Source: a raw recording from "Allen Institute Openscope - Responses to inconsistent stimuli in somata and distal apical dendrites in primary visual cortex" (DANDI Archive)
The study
Mice were habituated to repeating visual sequences with consistent features. Inconsistent events were then introduced over several sessions during two-photon imaging of layer 2/3 or layer 5 pyramidal cell bodies or distal apical dendrites, to ask how each responds and whether this changes with experience.

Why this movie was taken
It is one excerpt of many recordings, not chosen for its content; session 2 of 3 for awake, head-fixed female mouse 420011 (Rbp4-Cre_KL100;Camk2a-tTA;Ai93, 80 days old) on a running disc. Layer 5 distal apical dendrites, 20 µm deep, express GCaMP6f (brighter when calcium rises). Left: fluorescence. Right: dF/F against each pixel's clip median, 0% black to +56% white, dim pixels damped. Images A, B, C, D then grey, 0.3 s each, repeat every 1.5 s from 0.6 s; an inconsistent image replaces D at 19.5 and 21.0 s. Running is 1-2 cm/s for about 8 s, then about 0; pupil diameter is 0.55 mm at first, up to 0.64 mm near 8-10 s, 0.44 mm at the end. The 160 frames cover 0-47.58 s, about 0.3 s each (9 raw frames averaged), so faster changes are blurred. Pixels 1.04 µm; authors' motion correction, light smoothing, no bleaching correction; view may be rotated or mirrored.

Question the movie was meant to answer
Does dendritic calcium signal change during the image sequences, the inconsistent images, or changes in running and pupil, and where in the field?

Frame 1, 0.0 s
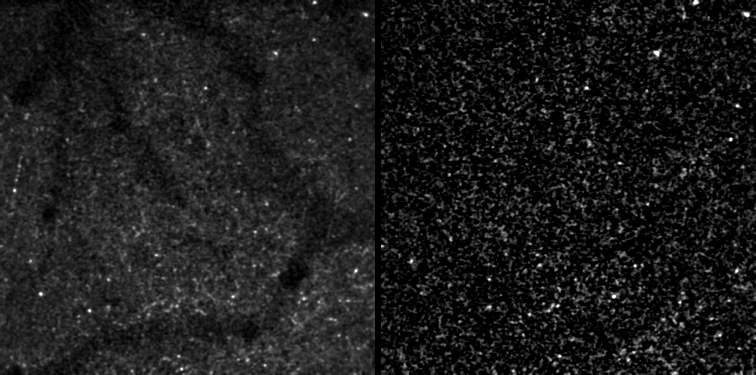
This is layer 1 of primary visual cortex, where layer 5 pyramidal neurons spread the thin distal branches of their apical tufts, hundreds of micrometres above their cell bodies. Tuft branches receive long-range feedback and neuromodulatory input. In other work, synaptic input, local NMDA or calcium spikes and back-propagating action potentials can all raise their calcium, which GCaMP6f reports as brightening that outlasts the event by hundreds of milliseconds. The experiment asks whether the tufts follow the familiar A-B-C-D sequence, react when D is replaced, or instead track running and arousal.

At this moment the mouse is walking slowly with a mid-sized pupil, and the tuft is mostly quiet. Labelled processes form a dim, dense mesh, with a beaded neurite at one edge and fine segments elsewhere. The dark bands and round gaps are probably blood vessels, which exclude the indicator or shade the tissue below. Only scattered small spots exceed their own median, some bright at rest too; these are probably spines or branches crossing the plane, though layer 5 axonal boutons are possible. No long branch is lit along its length, so there is no sign of a tuft-wide calcium event. The fine speckle between spots is mostly photon noise.

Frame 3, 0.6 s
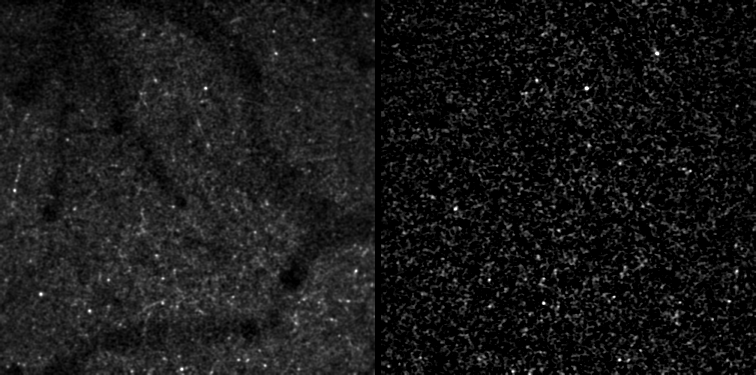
The tufts stay mostly quiet through the end of the grey interval, apart from one weak, local event. At 0.3 s a pair of neighbouring spots near the upper edge brightens together with a faint fork beside them, and all are gone by 0.6 s. Joint brightening over some 40 µm, lost within one frame, fits brief calcium entry in a short stretch of branch. Image A is only just arriving, so A did not cause it and a response to A cannot yet be judged.

The faint excess around the lower-right branches at the start has thinned out by 0.3 s, while fluorescence across the whole field falls by about 6% by 0.6 s. That would fit a small calcium signal decaying, but a slight change in focal depth as the mouse walks is at least as likely, and in-plane motion correction cannot undo axial movement.

One small spot in the upper field stays above its median throughout and is brightest now, so it may be a spine, bouton or branch cross-section with sustained calcium. Other spots dim or appear singly, and such uncoordinated changes do not suggest a tuft-wide spike.

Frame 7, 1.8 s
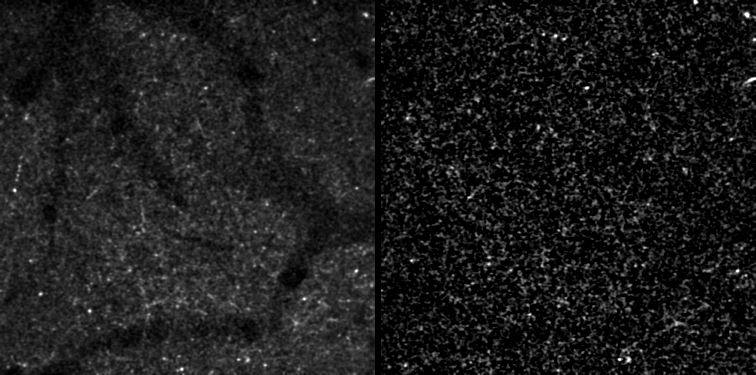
The tuft stays quiet through A, B and C, then a short forked process and the neighbouring spot pair near the upper edge brighten together in the frame at 1.5 s, as D is shown. This is the same place that lit weakly at 0.3 s, during grey, and it is now more than twice as strong. By 1.8 s the fork has fallen to about a quarter of that level. A drop of this size in 0.3 s is what GCaMP6f decay alone would give after a brief event, with half-decay near 0.14 s in V1 of one transgenic line (PMC4177405). So this looks like brief calcium entry confined to a small stretch of branch, perhaps from clustered synaptic input, although I can't exclude part of a wider event in a branch mostly out of plane. Frames with closely similar focus leave the fork dark, which makes movement into the plane less likely.

A second, curved process at the right edge appears at 1.5 s but is brighter at 1.8 s, as grey returns, when spots in the upper-right corner also light up. The different time courses argue against one shared signal. One full cycle cannot tie any of this to D, and the weak event in grey shows that the branch can also light without D on the screen.

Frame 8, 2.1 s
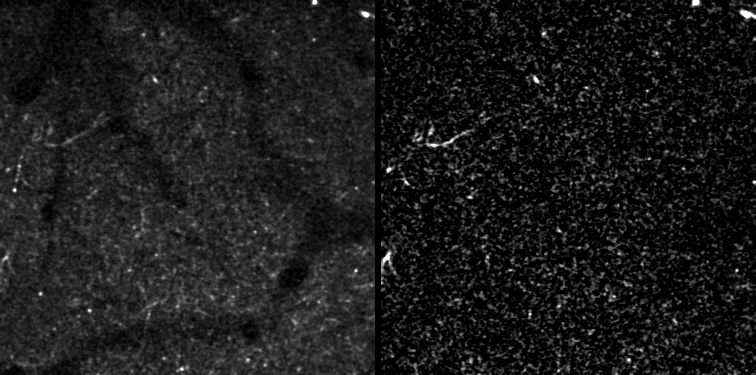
A stretch of tuft dendrite now carries the first long calcium signal. A curved branch, some 70 µm long and barely detectable at 1.8 s, has lit up along much of its length with short processes beside one end, and a forked process at the left edge has brightened in step. Signal spread along a branch, not confined to a spine, suggests a regenerative event such as a dendritic calcium or NMDA spike, or back-propagating action potentials. The two left-hand processes may belong to one active tuft, but no in-plane link shows this.

The upper-right spots, weak at 1.8 s, make their own largest jump in this same frame, and a small source in the upper field between the two groups lights too. One event shared across much of the field is therefore possible, as is near-coincident activity of several tufts. The curved process at the right edge has meanwhile faded, so at least one source keeps a different schedule. Axial motion may add a little, but fine structure elsewhere matches the previous frame as well as in other neighbouring frames, so calcium is the likelier cause. The rise falls between grey and the return of A; it could equally be a late response to D or spontaneous activity.

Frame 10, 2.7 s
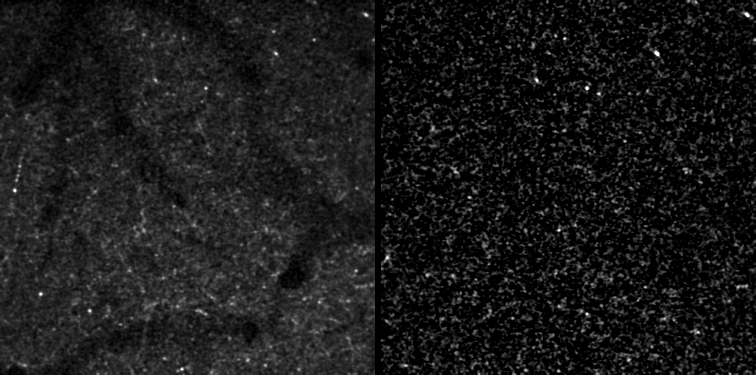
The tuft's branch-wide calcium event is ending. The curved branch, its short side processes, two small segments below it and the fork at the left edge all hold or slightly increase their signal at 2.4 s, then fall together to roughly a quarter to a third of that by 2.7 s, with the clearest trace left at the fork's tip. This shared rise, plateau and fall strengthens the idea that they belong to one active tuft.

The fall needs no loss of focus: GCaMP6f in V1 of one transgenic line halves in about 0.14 s (PMC4177405), so 0.3 s would leave about a quarter once calcium entry stops. Fine structure elsewhere in the field changes no more at this step than at others, and the beaded neurite stays visible, so movement out of the plane is a secondary possibility. The plateau over two frames suggests that calcium entry lasted a few hundred milliseconds or repeated.

In the upper right, the edge spot and the corner spot already fall at 2.4 s, one frame before the branches, so they peaked earlier although they rose together. The branch signal spans A and B, which does not show that either drove it.

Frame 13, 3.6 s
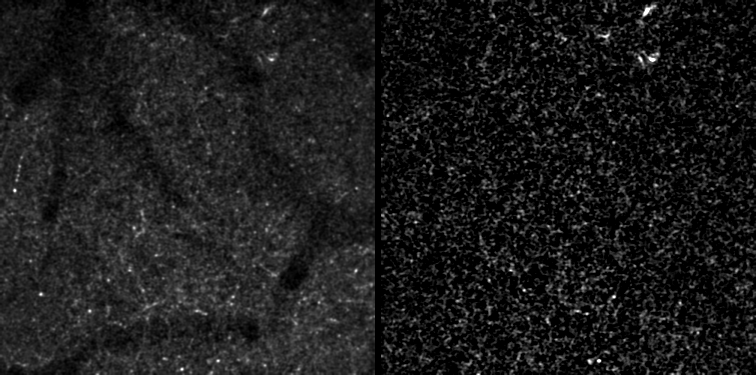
Calcium activity in the tuft now passes between short stretches of branch in the upper field, with no return of the long branch event. At 3.0 s, as D appears, the spot pair and short fork near the upper edge brighten together, hold through 3.3 s, then fall to about a quarter by 3.6 s. They occupy the same place as the signal at D one cycle earlier, so the same small stretch of branch is active again. D may help drive it, but two cycles are weak evidence, and a weaker event at 0.3 s came during grey.

By 3.6 s, as A returns, curved segments further toward the upper-right corner have lit strongly; the one nearest the edge was undetectable at 3.3 s, and the lower cluster surrounds a spot already bright. That could be local spikes or clustered input on another branch. Frames with similar focus before and after leave both the fork and the corner segments dark, and the fork's loss matches GCaMP6f decay, so this swap is more likely successive calcium entry than dendrites moving through the plane, although small axial shifts remain. The corner spot has faded and the persistent upper spot has gone, while the rest of the tuft stays quiet.

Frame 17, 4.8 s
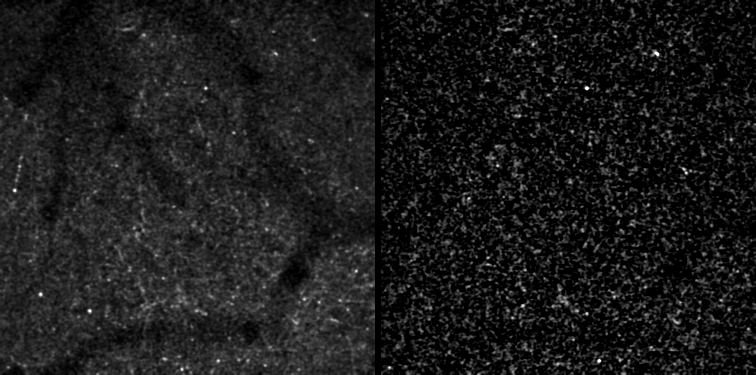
The tuft falls back to quiet: the strong calcium signals toward the upper-right corner largely end within one frame, as A gives way to B. By 3.9 s the segment nearest the edge has dropped to about a quarter and the lower cluster has shrunk to compact spots. So fast a loss fits a short event cleared at the pace of GCaMP6f, though branches leaving focus would look similar.

One spot remains at that cluster through 4.8 s. Another in the upper middle field, the one that stayed bright through the first second, returns at 3.9 s and is still there through C, D and grey. Signal outlasting several images suggests sustained or repeated calcium entry in a spine, bouton or branch cross-section, or a bright structure held in focus.

D at 4.5 s evokes no fork like those of the two previous cycles, weakening the idea that D reliably drives it. At 4.8 s, in grey, a faint horizontal process shows near the upper edge, to the side of the fork. It could be weak calcium entry in another branch or a structure moving into the plane; this frame cannot tell which.

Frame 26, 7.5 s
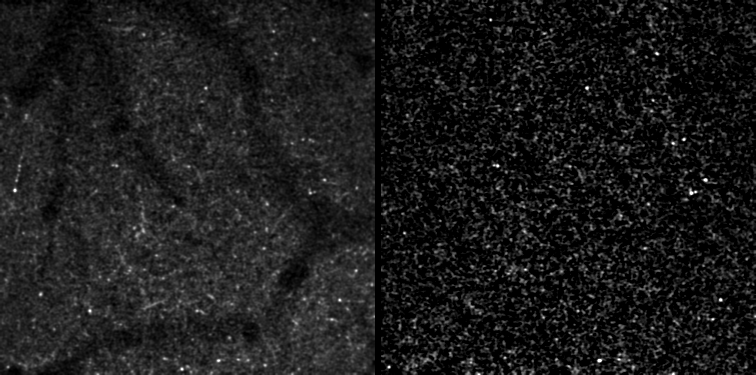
A new stretch of tuft lights briefly, and then the tuft is quiet for most of two cycles. At 5.1 s, as A returns, an oblique process almost 60 µm long in the upper field brightens in one frame, together with the horizontal process nearer the upper edge that was just visible at 4.8 s. Both are gone by 5.4 s. Two neighbouring processes rising together fit one short event in a single branch system, such as a local or back-propagated spike, although no bright link joins them.

The D starting at 6.0 s brings no fork near the upper edge, only brief spots among the lower branches, and D's arrival at 7.5 s shows none either, further weakening the idea that D reliably drives that branch.

A small cluster beside the right-hand vessel lights at 6.3 s and is still lit at 7.5 s, with another pair of spots just above it. Calcium outlasting several images suggests sustained or repeated entry in spines, boutons or crossing branches. However, a fine central segment is lost as the cluster appears, so a focal shift may contribute. A short process in the lower-right corner is brightest at 6.6 s and gone by 7.2 s.

Although the mouse is nearing its widest pupil, overall fluorescence is no higher than in the first seconds.

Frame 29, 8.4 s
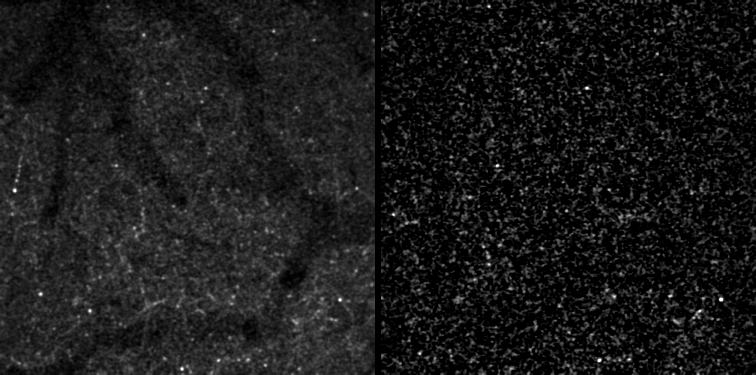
The tuft stays without a branch-wide event through D, grey and A as the mouse comes to a stop and its pupil nears its widest. Activity moves from one small group of sources to another. The cluster beside the right-hand vessel holds its signal through 7.8 s, then disappears by 8.1 s, and the pair above it drops out one spot at a time, the last gone by 8.4 s. This could be calcium being cleared after separate local entries.

Meanwhile, spots in the lower-right corner brighten at 8.1 s and resolve into a short, faint process by 8.4 s, while fine branches in the lower field look sharper and the nearby vessel shadow becomes more compact. The end of walking has therefore probably shifted the focal plane, which could explain much of both the loss and the gain. The beaded neurite and several bright spots persist across the change. Neither the D at 7.5 s nor the high arousal produces a field-wide rise.

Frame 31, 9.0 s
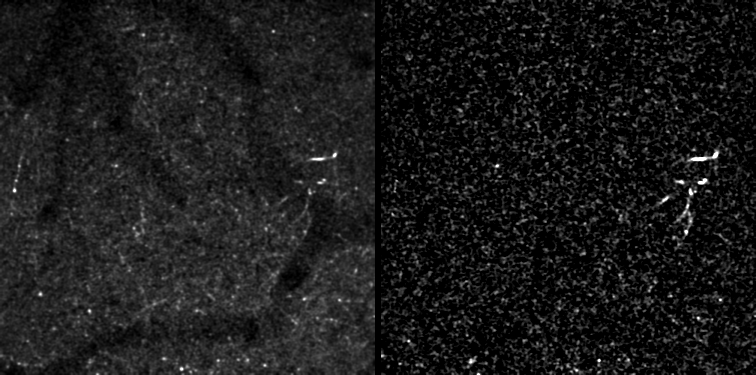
A second multi-branch calcium event has begun in the tuft, beside the right-hand vessel. At 8.7 s, during C, a short bright branch, an oblique segment and a thin forked process below it all rise from close to nothing. By 9.0 s, as D arrives, each has roughly doubled, and together they span roughly 100 µm. At 8.7 s all three parts stand at about 45% of their 9.0 s level, so they rise on the same schedule, with no sign of calcium spreading from one to another at this frame rate. That suggests a regenerative event in one branch system, such as a dendritic calcium spike or back-propagating spikes, with gaps where branches leave the plane. Separate neighbouring dendrites remain possible.

The vessel shadow lengthens and the lower-right branches fade at this step, so the plane may have moved slightly. Focus is a weak explanation for the event, though, since earlier frames with closely similar focus show these branches dark.

The onset precedes D, so D did not trigger it. It follows the end of walking, near peak pupil size, but the rest of the field stays quiet, and one coincidence cannot establish an arousal effect.

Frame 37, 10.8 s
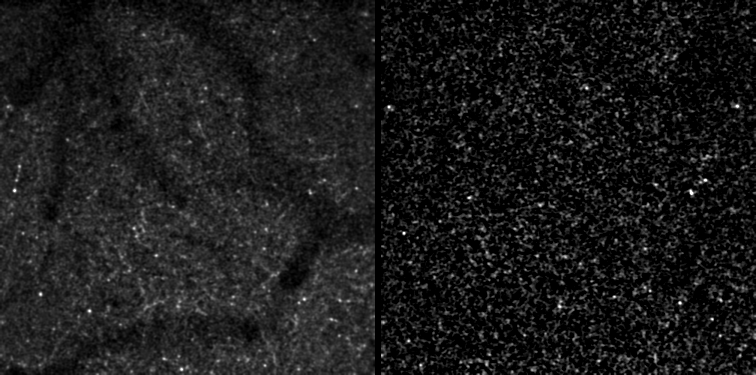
The branch-wide calcium event ends within one frame, and the tuft is then quiet through grey, the next full A-B-C-D sequence and the return of grey. By 9.3 s, as D gives way to grey, the bright branch beside the right-hand vessel has fallen to about 15% of its level, and the oblique segment and fork to about a quarter. That is close to what GCaMP6f decay leaves 0.3 s after calcium entry stops, so the event was brief. The lower-right branches sharpen at the same step, so a little movement out of focus may add to the loss but is not needed to explain it.

Two compact spots within that branch group, where the small cluster sat before the event, stay lit through 10.8 s, weaker at 10.2 s. They may be spines, boutons or branch crossings with sustained calcium.

The D at 10.5 s does not bring the branch back, fitting an event independent of D. Only scattered single spots flicker elsewhere, and overall fluorescence stays at the level of the first seconds, so the wide pupil is accompanied by no further field-wide rise.

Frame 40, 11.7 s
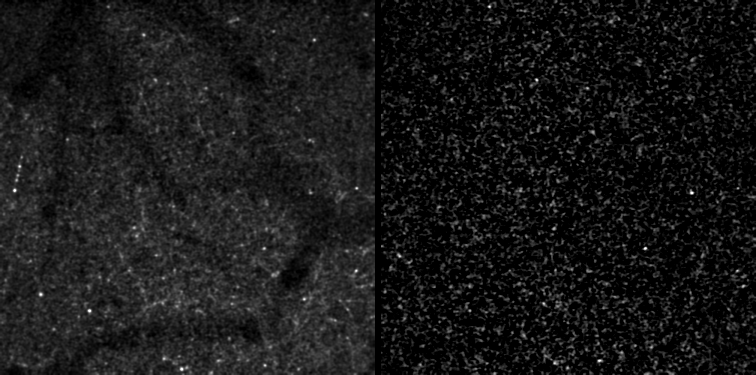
The tuft stays without a branch-wide event through grey, A, B and the arrival of C, so another return of the familiar sequence recruits no detectable shared response. At 11.1 s, as A begins, a short process near the lower-right edge and scattered spots in the lower field brighten weakly. The process has gone by 11.4 s and most of the spots by 11.7 s, which fits brief local calcium entry or structures crossing the plane.

Of the two spots left in the branch group beside the right-hand vessel, one disappears and the other dips at 11.1 s but remains at 11.7 s. A second isolated spot, nearer the centre, also lasts through B and C; each could be a separate spine, bouton or branch crossing.

By 11.7 s the fine mesh is slightly dimmer, while more beads of the left-hand neurite stand out and vessel shadows have changed. A focal shift is therefore likelier than a tuft-wide calcium fall, although waning arousal could contribute.

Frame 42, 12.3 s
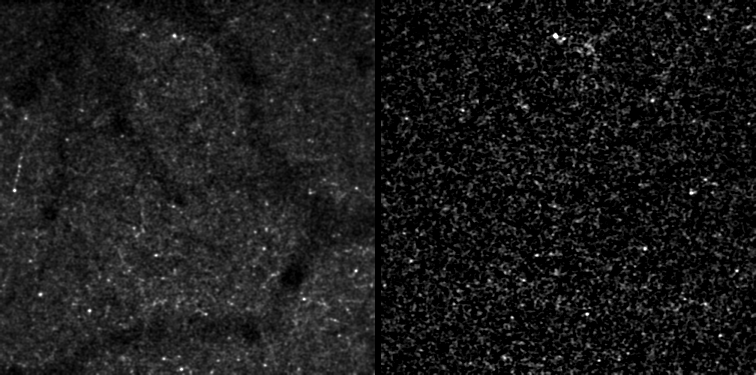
The tuft still shows no long branch event as D plays and gives way to grey, but the small branch stretch near the upper edge becomes active again. The compact pair of sources is undetectable in the frame starting at D onset (12.0 s) and strong by 12.3 s, with a patchy fork beside it. Pair and fork lie exactly where the signals of 1.5 and 3.0-3.3 s lay, so this is the same stretch of dendrite, silent for about 9 s in between. Brief calcium entry there fits repeated clustered input or a recurring local spike. It now comes about one frame later relative to D and follows several Ds with no such signal, so D is at most one of several conditions for it.

The plane also moves a little: between 12.0 and 12.3 s the lower-right vessel shadow shrinks from elongated to round, and a fine branch in the lower field is lost. Recent frames with similar overall focus leave the upper-edge branch dark, so focus alone is unlikely. The isolated spot nearer the centre drops out at 12.0 s and returns at 12.3 s, tracking the shift, so its flicker is probably axial movement. The spot beside the right-hand vessel brightens at 12.0 s and stays lit across the shift, which better fits sustained calcium.

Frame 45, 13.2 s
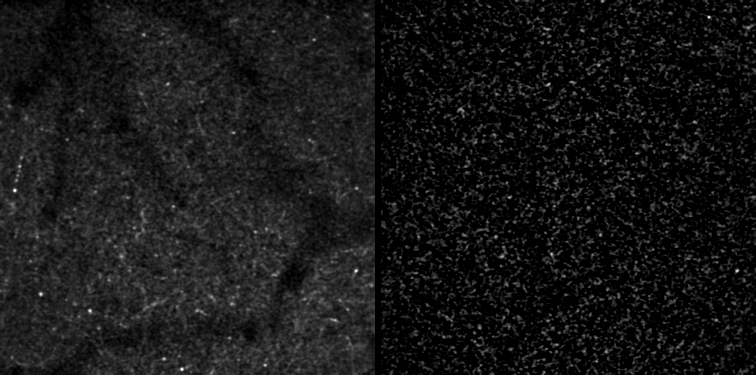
The tuft returns to near-complete quiet as grey gives way to A, B and the start of C. The paired sources near the upper edge hold their signal through 12.6 s, with the fork beside them still clear, and both are at background by 12.9 s. Brief calcium entry followed by clearance would fit. The lower-right vessel shadow lengthens and a fine oblique branch reappears in the lower field at that step, so some loss of focus may add to it. The isolated spot nearer the centre weakens and vanishes with the same shift.

The spot beside the right-hand vessel instead fades stepwise from 12.3 s and is undetectable by 13.2 s, which better fits calcium gradually clearing. The beaded neurite persists.

The mesh as a whole now dims: fluorescence over the field falls by about 7% from 12.3 to 13.2 s, while the pupil narrows. That is far too fast for bleaching. Reduced background calcium in the many unresolved dendrites as arousal wanes would fit, but the fall includes the vessel shadows, so a focal shift or changing light absorption by blood could also contribute. A and B recruit no shared response.

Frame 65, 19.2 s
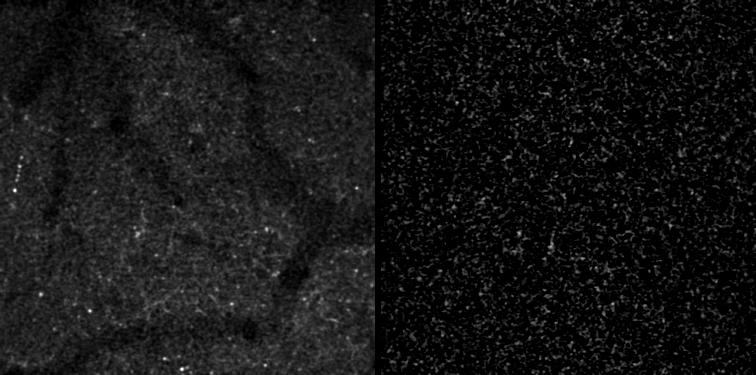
The tuft stays largely quiet through about four more familiar cycles, up to the C just before the first inconsistent image, with only faint or short branch signals. The upper-edge pair and fork return weakly at 15.3 s, in grey. At 15.9 s, after A, a thin oblique process some 85 µm long shows faintly in the upper field; at 16.2 s only a short stretch of it remains. At 17.7-18.0 s, as C gives way to D, a short process left of the right-hand vessel brightens and then fades over the next two frames. These fit brief calcium entry in single branches, weaker than the two multi-branch events.

Other activity is point-like, such as the spot beside the right-hand vessel at 16.8-17.1 s. A thin vertical branch in the lower middle field stands out, on and off, from about 14 to 20 s, but its visibility follows the changing focal plane, so movement is its likelier cause.

The mouse is still and the pupil narrower. After its abrupt dimming, the mesh is nearly steady, only about 3% lower by 19.2 s, which slow bleaching or falling arousal could explain. The beaded neurite persists. No response shared across the field follows the familiar images, and this is the baseline for judging the replaced D.

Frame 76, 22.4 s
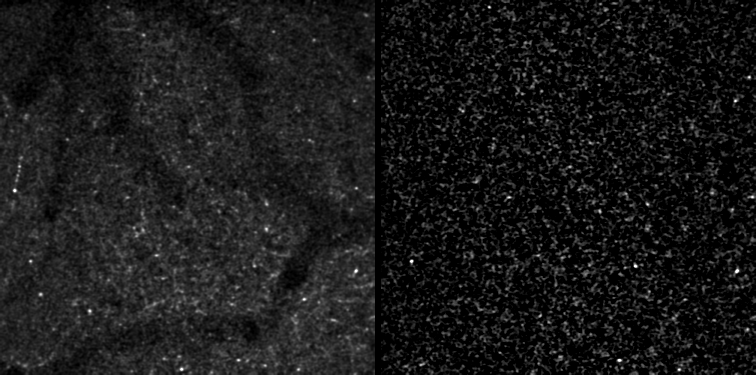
The tuft shows no prompt, field-wide calcium response to either inconsistent image; branch-like activity is local and brief, while the mesh brightens slowly. One spot beside the lower end of the right-hand vessel is lit from the frame covering the first replacement (19.5 s) through 20.0 s and is gone by 20.3 s. No branch lights with it.

At the second replacement (21.0 s), an elongated segment near the upper edge is already rising faintly in the frame that covers the image, is strong at 21.2 s as grey begins, with a thin process beside it, and is almost gone by 21.5 s. This fits brief calcium entry in one or two short stretches of branch, perhaps driven by the image. However, similar short events occurred during familiar sequences and the first replacement evoked none, so one coincidence is weak evidence.

Fluorescence across the field then climbs unevenly, by about 7% from 20.0 to 22.4 s, around the return of the familiar D, when isolated spots also stand out at several sites. The pupil widens slightly over the same seconds, so mild arousal, perhaps evoked by the replaced images, would fit. The right-hand vessel shadow also lengthens, so some of the spots probably moved into focus.

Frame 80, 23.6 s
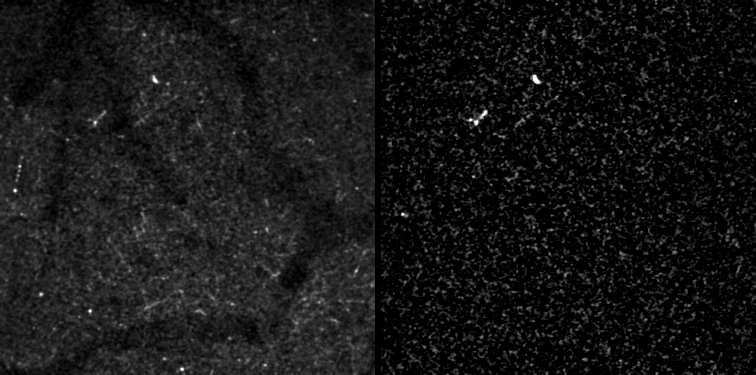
Two short stretches of tuft dendrite in the upper field now become active as the familiar A gives way to B. After the scattered spots seen around D have mostly faded by 23.0 s, a compact, curved process appears strongly at 23.3 s and is brighter still at 23.6 s. A second site roughly 70 µm away is at under half its peak at 23.3 s and becomes a bright, short, forked process by 23.6 s. The curved process lies where a small source lit with the first long branch event at 2.1 s, so this place takes part in more than one event. Near-synchronous onset could mean one tuft's branches sharing a dendritic spike or back-propagating spikes, but no bright link joins them, so local events on separate branches are equally possible.

Fine segments sharpen across the field while some spots near the right-hand vessel fade, so the plane shifts a little, but frames with closely similar focus leave the fork dark, and both sites rise too strongly for focus alone.

The onset comes about 2 s after the second inconsistent image, during familiar images, so it is not a prompt response to it. The mesh has meanwhile fallen back about 5% from its level at 22.4 s, so no field-wide rise accompanies the two sites.

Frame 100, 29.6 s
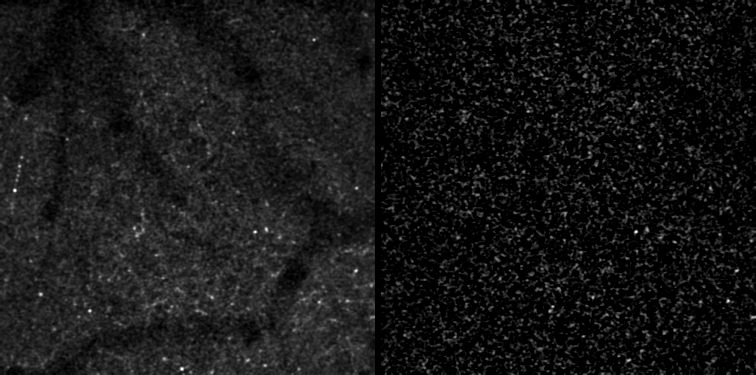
The two active stretches of tuft dendrite fall to about a fifth by 23.9 s and are silent by 24.5 s, so calcium entry there lasted little more than half a second. The fall matches GCaMP6f decay, and their joint disappearance also allows a shared source.

Over the next three and a half familiar cycles, activity returns to stretches that were active before. The short process left of the right-hand vessel, last lit at 18.0 s, brightens at 25.4 s, as D begins, persists while fading through 26.0 s, and is gone by 26.3 s. Another short process in the lower middle field lights with it at 25.4-25.7 s. A thin process and a spot appear toward the upper-right edge at about 26.3-26.6 s. At 27.5 s, as grey gives way to A, the upper-edge pair and its fork light for one frame. Recurrence at fixed places fits dendrites that are repeatedly driven, or repeatedly near the plane.

The D sampled at 28.7 s brings back neither of the first two processes, so the images show no consistent effect. No branch-wide event follows the inconsistent images in this interval. By 29.6 s a fine branch in the lower field is lost while nearby spots sharpen, so the remaining bright points partly reflect a focal shift.

